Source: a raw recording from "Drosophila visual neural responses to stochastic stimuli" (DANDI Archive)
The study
The authors image neurons of the motion-detection circuit in the optic lobe of living fruit flies during visual stimulation, and alter ion channel expression in single cell types to ask how the timing of inputs to the direction-selective T4 and T5 cells sets speed tuning.

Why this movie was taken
It is one of many recordings made to measure visual responses of individual cell types; this female fly is a control with no manipulation listed. Other flies in the collection carry altered potassium channels in Mi1. Mi1 neurons, excitatory inputs to T4, express GCaMP6f (brighter when calcium rises), imaged by two-photon microscopy (930 nm) and shown as one grey panel. The clip is an excerpt (raw frames 5689-6468 of 10105), 4 raw frames averaged per frame: 195 frames, about 0.31 s apart, 0 to 59.69 s, using the stated 13 Hz (the series header says 3 Hz, taken to be an error). Averaging hides faster changes. The stimulus during this clip is not stored; horizontal stripes or uniform flicker are probably stray stimulus light. Stored frames appear already motion-corrected, so jumps or black margins may occur. Light smoothing, fixed contrast; bleaching not corrected. Scale not recorded; orientation may be rotated or mirrored. The clip was not chosen for its content and may be uneventful.

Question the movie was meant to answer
Does calcium in Mi1 neurons of a control fly change during a visual-stimulus session, and if so where and with what time course?

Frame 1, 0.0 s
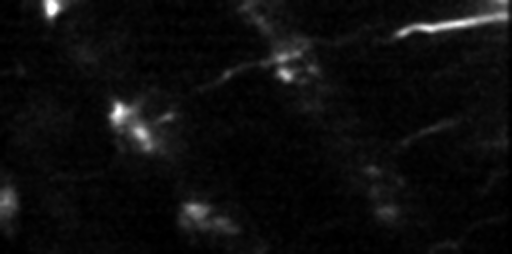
Mi1 neurons carry the ON (brightening) signal through the fly's medulla, with roughly one cell per column, each looking at one point in visual space. From other work, Mi1 has dendrites in layers M1 and M5 and outputs in M9/M10 (PMC5991427), where it excites T4 with acetylcholine (PMC8891015). Light increments quiet glutamatergic L1 cells, and Mi1 depolarizes. Glutamate-gated GluClα and GABA-gated Rdl chloride channels both shape this response, and it survives loss of GluClα from Mi1 alone (PMC6845231). Potassium channels that set Mi1's membrane speed could shift the timing T4 uses. This control fly supplies the unaltered response, with GCaMP6f reporting calcium.

Here several Mi1 cells are cut in section. A bright axon runs from one edge through a knot of branches to a brighter, beaded arbor. Matching arbors in other columns form two slanted rows. The outer row (upper and lower arbors, top-edge profile) is probably M1 and the knot's row M5, because in another control fly cell bodies send neurites into the matching outer row; M9/M10 then lies out of view. A rounded profile at the side edge, beyond that row and about as large as those cell bodies, is probably a cell body. One frame cannot separate calcium from expression or depth, so this is only a baseline.

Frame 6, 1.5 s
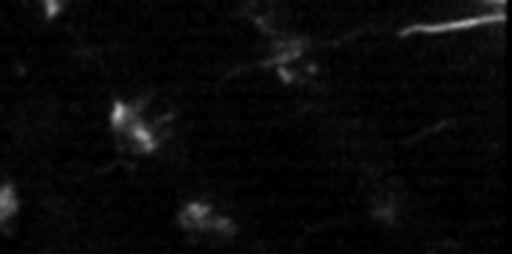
Calcium is probably falling in several Mi1 cells at once. The bright axon loses GCaMP6f signal in small steps, mostly after 0.6 s, and so do the knot of branches it passes through, the thinner axon in a neighbouring column and the arbor patch below it. The profile at the top edge loses most, well over half. The upper arbor dims by about a third. The lower arbor first brightens slightly and falls only between 1.2 and 1.5 s. The side-edge profile hardly changes.

A shared decline would fit Mi1 cells relaxing after earlier excitation, as inhibition returns when their points in space darken. Pumps and exchangers would then clear calcium, and the indicator's own unbinding would blur the time course. The later drop in the lower arbor suggests that not all columns receive the same input.

The axon stretch between the two layers nearly vanishes while a fine process beyond the upper arbor becomes visible, so a small depth shift may add to some changes. A later recovery at the same focus would favour calcium.

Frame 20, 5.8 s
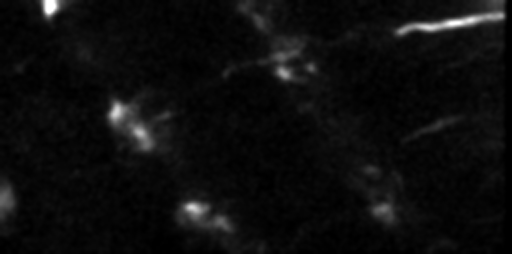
Calcium rises abruptly in Mi1 cells of several columns at once, probably because they depolarized together. Until 5.2 s most structures stay dim or fade further, apart from a brief lift in the branch knot near 4.0 s. The top-edge profile starts to rise at 5.2 s. By the next frame, 5.5 s, GCaMP6f has brightened by about 60-110% in the bright axon, the top-edge profile, the knot, the lower arbor, the thinner neighbouring axon and its arbor patch. The upper arbor gains about a third by 5.8 s, and the side-edge profile barely changes.

The arbors keep their shape as they brighten, and the background stays dark, so calcium explains this better than refocusing or stray light. The recovery also strengthens the calcium reading of the earlier dimming.

Synchrony across columns would fit a brightening over a wide area of visual space, relieving Mi1 of inhibition that follows L1 glutamate release; without the stimulus record, this remains a guess. If the side-edge profile is a cell body, its calcium would be expected to change less and later than that of fine branches.

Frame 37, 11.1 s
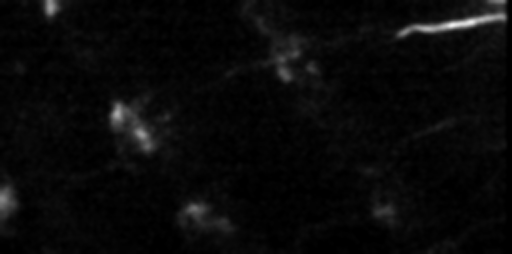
Mi1 cells hold their raised calcium for more than four seconds, then lose a large part of it together in one step. From 5.8 to 10.2 s the bright axon, top-edge profile and thin neighbouring axon stay high, with a peak near 8.6 s in nearly all structures. GCaMP6f usually decays within about a second, so this plateau probably needs continued or repeated depolarization rather than slow indicator decay after one pulse.

The columns differ within the plateau. Both arbors dip by 9.2 s; at 10.2 s the upper arbor and the branch knot on its axon are high again, while the lower arbor recovers only partly and the arbor patch keeps declining. This split fits Mi1 cells following light at different points in space.

Between 10.2 and 10.5 s every responding structure drops, by roughly a fifth to two fifths, and the decline continues to 11.1 s. So abrupt and shared a fall fits depolarization ending across columns, probably as inhibition returns, with calcium then cleared. The side-edge profile, highest near 10 s, falls only later and less.

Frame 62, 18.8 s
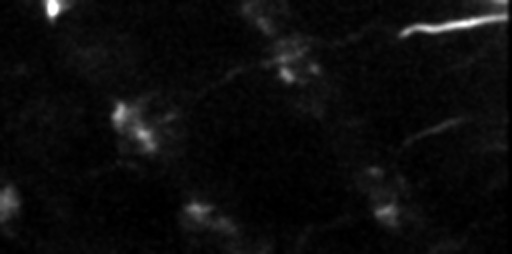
Mi1 calcium sinks to a trough, then returns in fluctuating steps that begin at different times in different columns and end in a shared jump. GCaMP6f in the bright axon and top-edge profile reaches its floor between about 12.6 and 14.2 s. The top-edge profile recovers first, climbing from 14.8 s to a peak at 15.4 s and dipping again at 15.7 s. The thin neighbouring axon and its arbor patch rise clearly only by 16.3 s.

Between 16.6 and 16.9 s all these structures, both arbors and the branch knot brighten together, by roughly 40-90%. They dip at 17.5 s and rise again at 17.8 s. By 18.8 s the bright axon, top-edge profile and patch are high, but the lower arbor has slipped back well below its 16.9 s peak.

The staggered start fits inhibition easing at different points in space, and the joint jump fits a brightening across several of them. Both are guesses without the stimulus. Recovery after the trough shows that bleaching did not cause the decline. The side-edge profile drifts slowly and only slightly, arguing against a general rise in signal.

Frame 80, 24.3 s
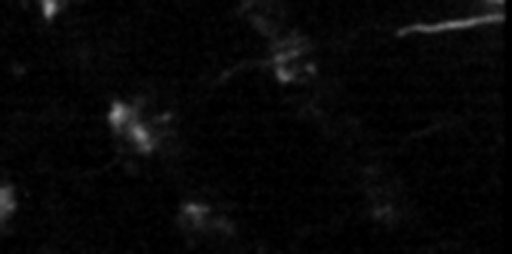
Mi1 cells make another abrupt, shared calcium rise, then decline over about four seconds, with some columns responding again on the way. Between 19.7 and 20.0 s GCaMP6f doubles in the branch knot, nearly triples in the lower arbor and grows by about half in the upper arbor. The bright axon gains too, while the top-edge profile and thin neighbouring axon, already high, gain less. The peak lasts about 0.3 s and is fading by 20.6 s.

The lower arbor has lost most of this rise by 21.2 s. At 21.8-22.2 s both arbors and the knot brighten a second time, while the thin axon and its patch keep sinking and the top-edge profile does not follow. A local brightening seen by some columns would explain this. All are low by 23.1 s, and the bright axon sinks further to 24.3 s.

So long a decline outlasts typical GCaMP6f decay, so depolarization probably wanes in steps as inhibition returns. The upper arbor, apparently on the bright axon, dims much less than that axon; it may keep more calcium entry, or overlapping processes may mask a fall.

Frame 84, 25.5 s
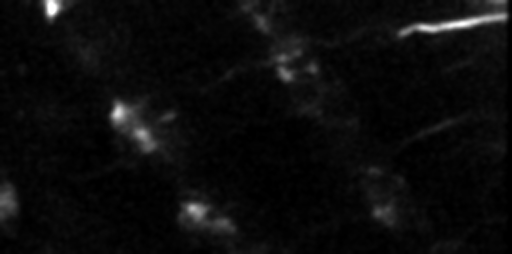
Mi1 cells across all the columns in view depolarize again almost together, reversing the slow decline. GCaMP6f reaches its low at 24.6 s. By the next frame, 24.9 s, it has more than doubled in the bright axon and the lower arbor and jumped in the top-edge profile, the thin neighbouring axon and its arbor patch, while the branch knot and upper arbor gain rather less. The side-edge profile barely changes.

An onset within about 0.3 s, after a fall lasting seconds, fits a sudden release from inhibition, probably by a brightening over a wide area. It also supports the idea that the slow fall followed waning input.

The upper and lower arbors then roughly level off, while the bright axon and top-edge profile climb until 25.5 s. Their columns may receive longer excitation, or the upper arbor may include steady signal from overlapping processes. A faint process between the two axons, probably another Mi1 axon, also emerges; a small depth shift may help reveal it.

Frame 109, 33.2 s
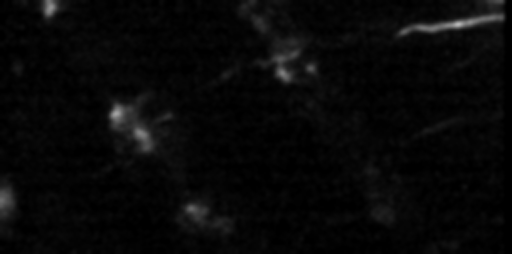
Mi1 cells reach a shared calcium peak through another abrupt step, then lose it in stages, with the columns finally separating. Between 26.2 and 26.5 s GCaMP6f jumps in the lower and upper arbors, branch knot, thin neighbouring axon and patch, and most structures peak at 26.8-27.1 s. They fall together between 27.4 and 27.7 s. The top-edge profile is high again by 28.6 s; both arbors rejoin at 29.5 s, and most structures drop by 30.8 s. These columns probably share wide-field input, with inhibition easing and returning more than once.

At 32.3 s the lower arbor nearly doubles and stays raised at 32.6 s, with smaller gains in the knot and upper arbor, while the bright axon and top-edge profile hardly respond and the patch stays nearly dark. Because the arbor keeps its shape, a more local brightening explains this better than refocusing. The response is almost gone by 33.2 s, when the thin axon is faint.

The side-edge profile varies little, so a general loss of signal cannot explain the decline.

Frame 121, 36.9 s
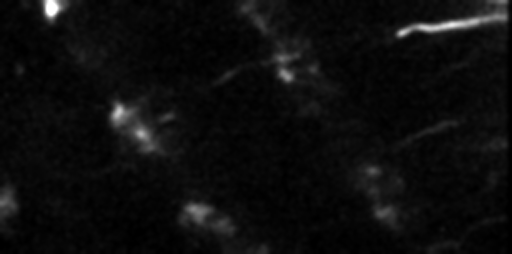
Mi1 cells in several columns stay at low calcium for about three seconds, then depolarize together again. GCaMP6f falls slightly further by 33.8 s. The bright axon and top-edge profile make a small, partial recovery at 35.1 s, which lasts until about 36.0 s and fades by 36.3 s. At 36.6 s the patch below the thin neighbouring axon begins to brighten. By 36.9 s the bright axon and top-edge profile have about doubled within one frame step, together with the lower arbor and, less strongly, the thin axon and branch knot. The upper arbor gains about a third.

This abrupt, shared onset again fits wide-field release from inhibition. The weak rise at 35.1 s may reflect a smaller or more local brightening; calcium channels that open steeply with voltage would exaggerate the contrast between the two.

The thin axon and patch, faint at 33.2 s, rejoin the response, so their column had been less active rather than lost from view. Faint processes near the patch also appear, perhaps other Mi1 axons. The side-edge profile hardly changes, arguing against a general signal increase.

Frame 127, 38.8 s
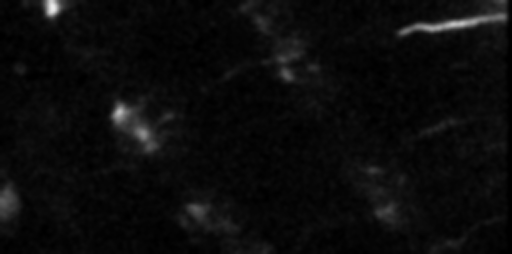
Mi1 cells lose most of this calcium rise within about 0.6 s, so the depolarization behind it was probably brief. GCaMP6f drops between 36.9 and 37.5 s in the bright axon, top-edge profile, thin neighbouring axon, its arbor patch and the lower arbor. This fall is about as fast as the indicator usually decays, unlike the long plateau after 5.8 s, which suggests that excitation ended promptly, perhaps as inhibition returned.

A smaller rebound follows at 38.2 s in both axons, the top-edge profile and the patch. The top-edge profile and bright axon ease again by 38.8 s, but the thin axon and its patch remain raised, so their columns probably keep some excitation. The lower arbor joins the rebound only weakly and is low again by 38.5 s, perhaps because its column views a different point.

The upper arbor dims only modestly, and the side-edge profile does not fall, which argues against a general loss of signal.

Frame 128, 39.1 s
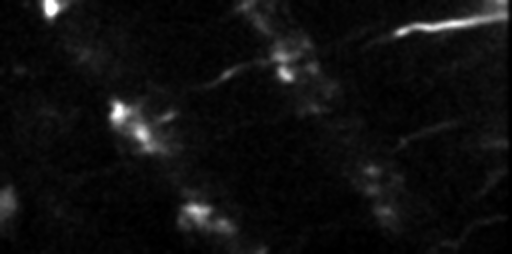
Mi1 cells depolarize together again, within a single 0.3 s frame step and only about two seconds after the previous abrupt rise. GCaMP6f more than doubles in the lower arbor and branch knot, rises by about three quarters in the upper arbor, and jumps in the bright axon, the top-edge profile and the axon stretch between the layers. Faint arbor between columns also brightens along both layers, so cells only partly in the plane probably join in. Such a sudden onset again fits wide-field release from inhibition.

The upper arbor, which usually gained less in earlier rises, now brightens clearly in its beads. It can therefore show substantial calcium rises, so steady overlapping signal cannot fully mask them. Stronger excitation could explain the difference.

The thin neighbouring axon shows a longer stretch without brightening clearly, and its patch gains only in its upper part, so that column probably received different input, though focus may contribute. The side-edge profile does not change, arguing against a general signal increase.

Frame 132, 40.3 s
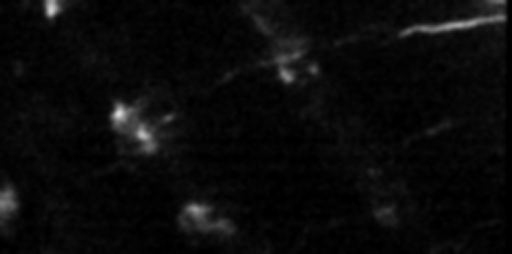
Mi1 cells reach their strongest shared response so far, then lose it quickly and at a different pace in each column. After a small dip at 39.4 s, GCaMP6f rises again at 39.7 s to the highest values yet in both arbors, the branch knot and the top-edge profile, so a second brief depolarization probably topped up the first. The patch under the thin neighbouring axon then fades sharply by 40.0 s, while both arbors stay fairly bright. By 40.3 s the arbors, bright axon, knot and top-edge profile have dimmed too.

A fall this quick fits excitation ending, probably as inhibition returns, with calcium cleared at about the indicator's own decay rate.

The side-edge profile, almost silent before, now brightens by about 40% and peaks at 40.0 s, one frame after the arbors. If it is a cell body, a delayed, damped rise would fit a strong signal reaching it from the branches. Its rise also argues against a general loss of signal. Fine processes beside the upper arbor sharpen from 40.0 s, so a small depth change may add to some losses.

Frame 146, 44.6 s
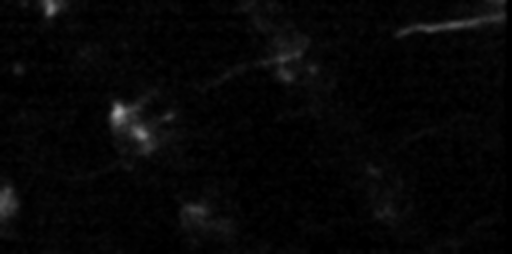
Mi1 cells relax over about four seconds to a low-calcium state, with no abrupt shared depolarization to interrupt the fall. GCaMP6f in the lower arbor drops by 41.8 s, recovers slightly at 42.5-42.8 s and is lowest at 44.6 s. The bright axon, top-edge profile, branch knot and upper arbor make the same small lift at 42.8 s, and the axon another at 43.7 s, before all reach a low at 44.6 s. The thin neighbouring axon and its patch follow roughly the same course.

This slow tail outlasts the indicator's usual decay, so after the quick loss at 40.3 s some depolarization probably persisted and then waned, perhaps as inhibition strengthened. The shared lift near 42.8 s may be a weak input.

The upper arbor again retains most signal. The axon between the layers becomes more continuous even as the bright axon dims, so a small depth shift probably contributes there. The side-edge profile also sinks by about a third, a slow return from its earlier rise. Since the other structures only return to levels seen in earlier troughs, bleaching explains little.

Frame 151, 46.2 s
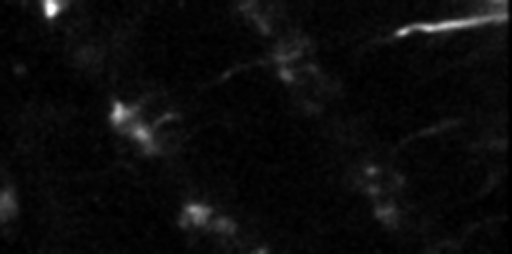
Mi1 cells in several columns depolarize together again, ending the slow relaxation. GCaMP6f barely changes by 44.9 s, then jumps by 45.2 s in the bright axon, top-edge profile, lower arbor, thin neighbouring axon and its patch. An arbor at the bottom edge, in the same row as the upper and lower arbors, also appears, so another column probably joins. This again fits wide-field release from inhibition.

Calcium then stays raised for about a second. Most structures dip at 45.8 s, while the bright axon ends at its highest for this rise, so excitation probably continues or repeats.

The upper arbor gains only about a fifth at the onset, whereas the top-edge profile, probably another column's arbor in the same layer, nearly doubles. The weak gain is therefore particular to the upper arbor or its column, not to the layer. A process beside the upper arbor lengthens and the inter-layer axon becomes patchier, so focus contributes there. The side-edge profile does not brighten, arguing against a general signal increase.

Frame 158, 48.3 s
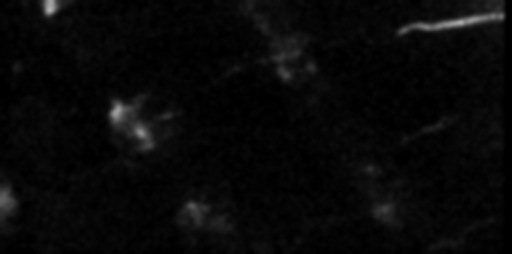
Mi1 cells keep calcium raised for nearly a second more, then relax over roughly 1.2 s, with the columns out of step. GCaMP6f rises further at 46.5 s in the bright axon, top-edge profile, both arbors and the branch knot, and the axon and top-edge profile stay high until 47.1 s, so depolarization probably continued for about two seconds after the 45.2 s onset. The arbor at the bottom edge fades first. The lower arbor, knot and top-edge profile ease by 47.4 s and have lost about half or a little less of their signal by 48.3 s, as has the upper part of the patch under the thin neighbouring axon. The lower part of the patch holds until about 47.7 s.

This graded decline is somewhat slower than the fall after 36.9 s, so excitation probably wanes as inhibition returns at different times across visual space, while pumps and exchangers clear calcium.

The upper arbor again dims least. The tissue shifts sideways slightly at 48.0 s, but the decline began before and continues after. The side-edge profile rises slightly to 47.4 s and then eases, which argues against bleaching.

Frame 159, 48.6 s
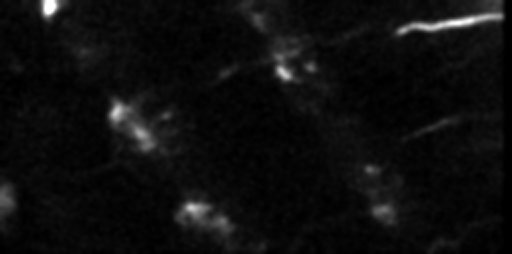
Mi1 cells in several columns depolarize together again, within one 0.3 s frame step and before the previous decline had levelled off. GCaMP6f more than doubles in the lower arbor, including its dimmer far end, in the branch knot and in the top-edge profile, and rises by about three quarters in the bright axon. The thin neighbouring axon and the patch beneath it join strongly, the patch roughly doubling, so this column was excited as well. The upper arbor gains about half.

Wide-field release from inhibition remains the likeliest cause. Abrupt shared rises such as those at 36.9, 39.1, 45.2 and now 48.6 s are unevenly spaced, which would suit the stochastic stimuli named in the dataset title better than a regular flash, though the stimulus here is unknown.

The inter-layer axon sharpens as the tissue settles from its earlier sideways shift, so its own gain may be exaggerated; the arbors brighten in place without changing shape. The side-edge profile changes little, arguing against a general signal increase.

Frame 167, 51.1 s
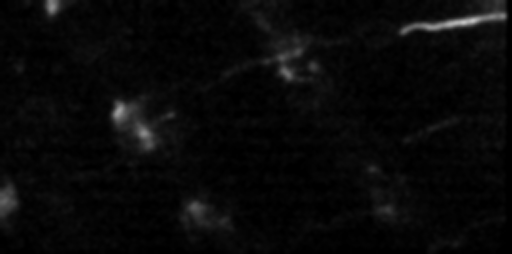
Mi1 cells lose this calcium rise at very different speeds in different columns, over about two seconds. GCaMP6f in the lower arbor starts to fall by 49.2 s and has lost over a third by 49.5 s, when the branch knot has dimmed too. The bright axon, thin neighbouring axon and top-edge profile stay high for longer.

At 50.2-50.5 s the knot brightens again and the bright axon reaches its highest level of this response, while the lower arbor does not join, so a second, more local excitation probably reached some columns. It ends abruptly: between 50.8 and 51.1 s the bright axon, knot and top-edge profile drop together by about a third or more, although the top-edge profile had already been declining. The thin axon and its patch fade over the same second.

The early loss in one column and the prolonged signal in another fit Mi1 cells viewing different points, with inhibition returning at different times. The upper arbor dims least overall. The tissue moves slightly near 51.1 s, but the side-edge profile hardly changes, arguing against general signal loss.

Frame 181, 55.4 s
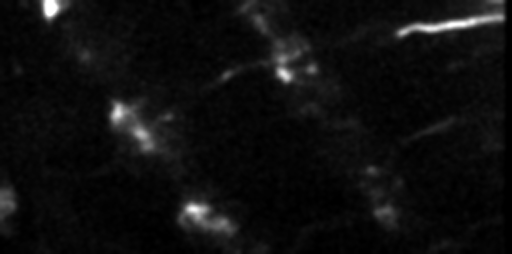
Mi1 cells sink to low calcium, make one partial response and then depolarize together strongly. GCaMP6f declines in most structures until about 53.5 s. At 53.8 s the branch knot and lower arbor nearly double, the upper arbor gains about half and the bright axon about 40%, but the top-edge profile and the patch under the thin neighbouring axon scarcely change. This rise is gone by 54.8 s, so a brief, local brightening, seen by some columns only, probably drove it.

The next response takes two frame steps. By 55.1 s the bright axon, top-edge profile and patch have roughly doubled and the lower arbor has risen too, while the knot and upper arbor hardly move; by 55.4 s these brighten as well and the others climb further. Wide-field release from inhibition fits best, perhaps reaching columns at slightly different times. If the knot and bright axon belong to one cell, the lag suggests uneven calcium entry along it, or that several cells contribute.

A faint arbor also appears between the top-edge profile and upper arbor, probably in another column. The side-edge profile hardly changes, arguing against a general signal increase.

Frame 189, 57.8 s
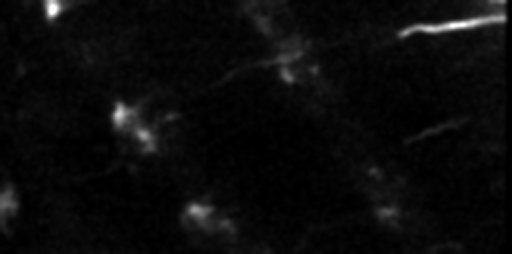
Mi1 cells lose this calcium rise in some columns while others keep or even renew it. GCaMP6f stays high at 55.7 s, then drops by 56.0-56.6 s in the lower arbor, upper arbor and branch knot. The bright axon and top-edge profile remain near their peak until 57.5 s. At 57.2 s the thin neighbouring axon and both parts of its patch reach their highest level of this response, above that at 55.4 s, and the lower arbor recovers slightly by 57.5 s. A second input, strongest in the thin axon's column, probably renewed the excitation there.

By 57.8 s most of these structures are falling again, probably as inhibition returns.

The bright axon stays bright while the branch knot on its path fades. Calcium may outlast the response there, or other cells may contribute to the knot; the inter-layer axon sharpens at 56.3 s and then thins, so focus may also play a part. The upper arbor dims only modestly, and the side-edge profile does not fall, arguing against general signal loss.

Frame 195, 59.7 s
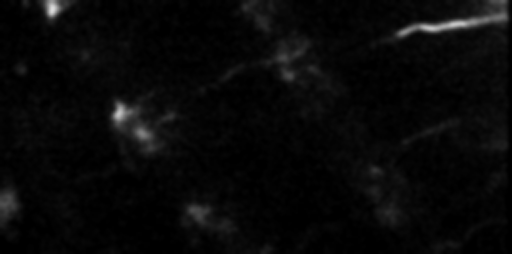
Mi1 cells finish relaxing, with small shared rises but no further strong depolarization before the clip ends. Between 57.8 and 58.2 s GCaMP6f falls in one step in the bright axon, top-edge profile and lower arbor, and the thin neighbouring axon and its patch dim too. A weak rise at 58.5 s follows in the axons, top-edge profile and patch. Most structures are low again at 59.1 s, and at 59.4 s both axons, the top-edge profile, the patch and the lower arbor lift together, by roughly a quarter to more than a half, before most ease.

The abrupt fall fits excitation ending, probably as inhibition returns. Because the small lifts are shared across columns, weak inputs are more likely than noise in any one cell. The bright axon and top-edge profile end above their deepest earlier troughs, so not every cell is at rest. The upper arbor changes little and the side-edge profile only slightly.

Overall, calcium in this control fly repeatedly rises within about 0.3-0.6 s across several columns, and falls either within about a second or over several seconds. Without the stimulus record, its visual cause remains inferred.

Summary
Mi1 neurons carry ON signals through the medulla to T4. From other work, they receive L1 input on dendrites in M1 and M5, send output from M9/M10, and depolarize to brightening through both glutamate- and GABA-gated chloride channels, not the L1-Mi1 synapse alone (PMC6845231). Here, axons and arbors of several Mi1 cells lie in two rows, probably M1 and M5. The output layer is then out of view, and the side-edge profile is probably a cell body.

GCaMP6f fell early, jumped across columns at 5.5 s, stayed high for more than four seconds and dropped together at 10.5 s. After a trough near 13-14 s, columns recovered at different times until a shared jump at 16.9 s. Further abrupt shared rises came at 20.0, 24.9, 26.5, 36.9, 39.1, 39.7 (the strongest for the arbors and knot), 45.2, 48.6 and 55.1-55.4 s. Smaller rises involved only some columns, for example near 22, 32.3, 50.5 and 53.8 s. At the end, the bright axon and top-edge profile remained above their deepest troughs. Wide-field release from inhibition is a plausible cause, not one the movie shows.

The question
Mostly answered for where and when, not for why. Mi1 calcium very probably changes: between low and high frames, signal varies about threefold in the bright axon, top-edge profile, lower arbor and thin axon, and slightly more in its patch. The branch knot changes a little over twofold, the upper arbor less, and the side-edge profile least. Rises take about 0.3-0.6 s. Falls are quick (10.2-10.5, 36.9-37.5, 50.8-51.1 s) or drawn out (40.3-44.6 s).

Sideways motion was slight, the jumps remain after alignment, and arbors keep almost the same pattern when bright and dim, so refocusing cannot explain the main events, though it may affect the finest processes. Trough levels stay similar through the clip, so bleaching explains little. Other control clips ranged from nearly flat to continual fluctuation, so this timing is not a fixed property of Mi1. Visual cause, latency and receptive fields cannot be determined; the times assume 13 Hz.

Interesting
1. The side-edge profile rarely followed the arbors, but rose by about 40% at 39.7-40.0 s, peaking one frame after them. A cell body receiving a damped, delayed signal would explain this. Confidence is low, because the profile is cut by the edge and identity is inferred. Imaging a volume that includes the whole cell would test it.

2. Falls differ between columns in the same response: after 48.6 s the lower arbor faded early while the bright axon stayed high for two seconds, and at 57.2 s the thin axon's column rose again. Confidence in the pattern is moderate, in the cause low; columns probably see different light. Mapping each column's receptive field would test this, and comparing flies with altered Mi1 potassium channels would show whether repolarization also shapes the tails.

3. The branch knot and bright axon, apparently one cell, sometimes part company: the knot gained more at 53.8 s, but the axon led it by a frame at 55.1 s and outlasted it near 57 s. Calcium may be handled locally, or several cells may form the knot. Confidence is low. Labelling single cells and imaging whole volumes would test it.

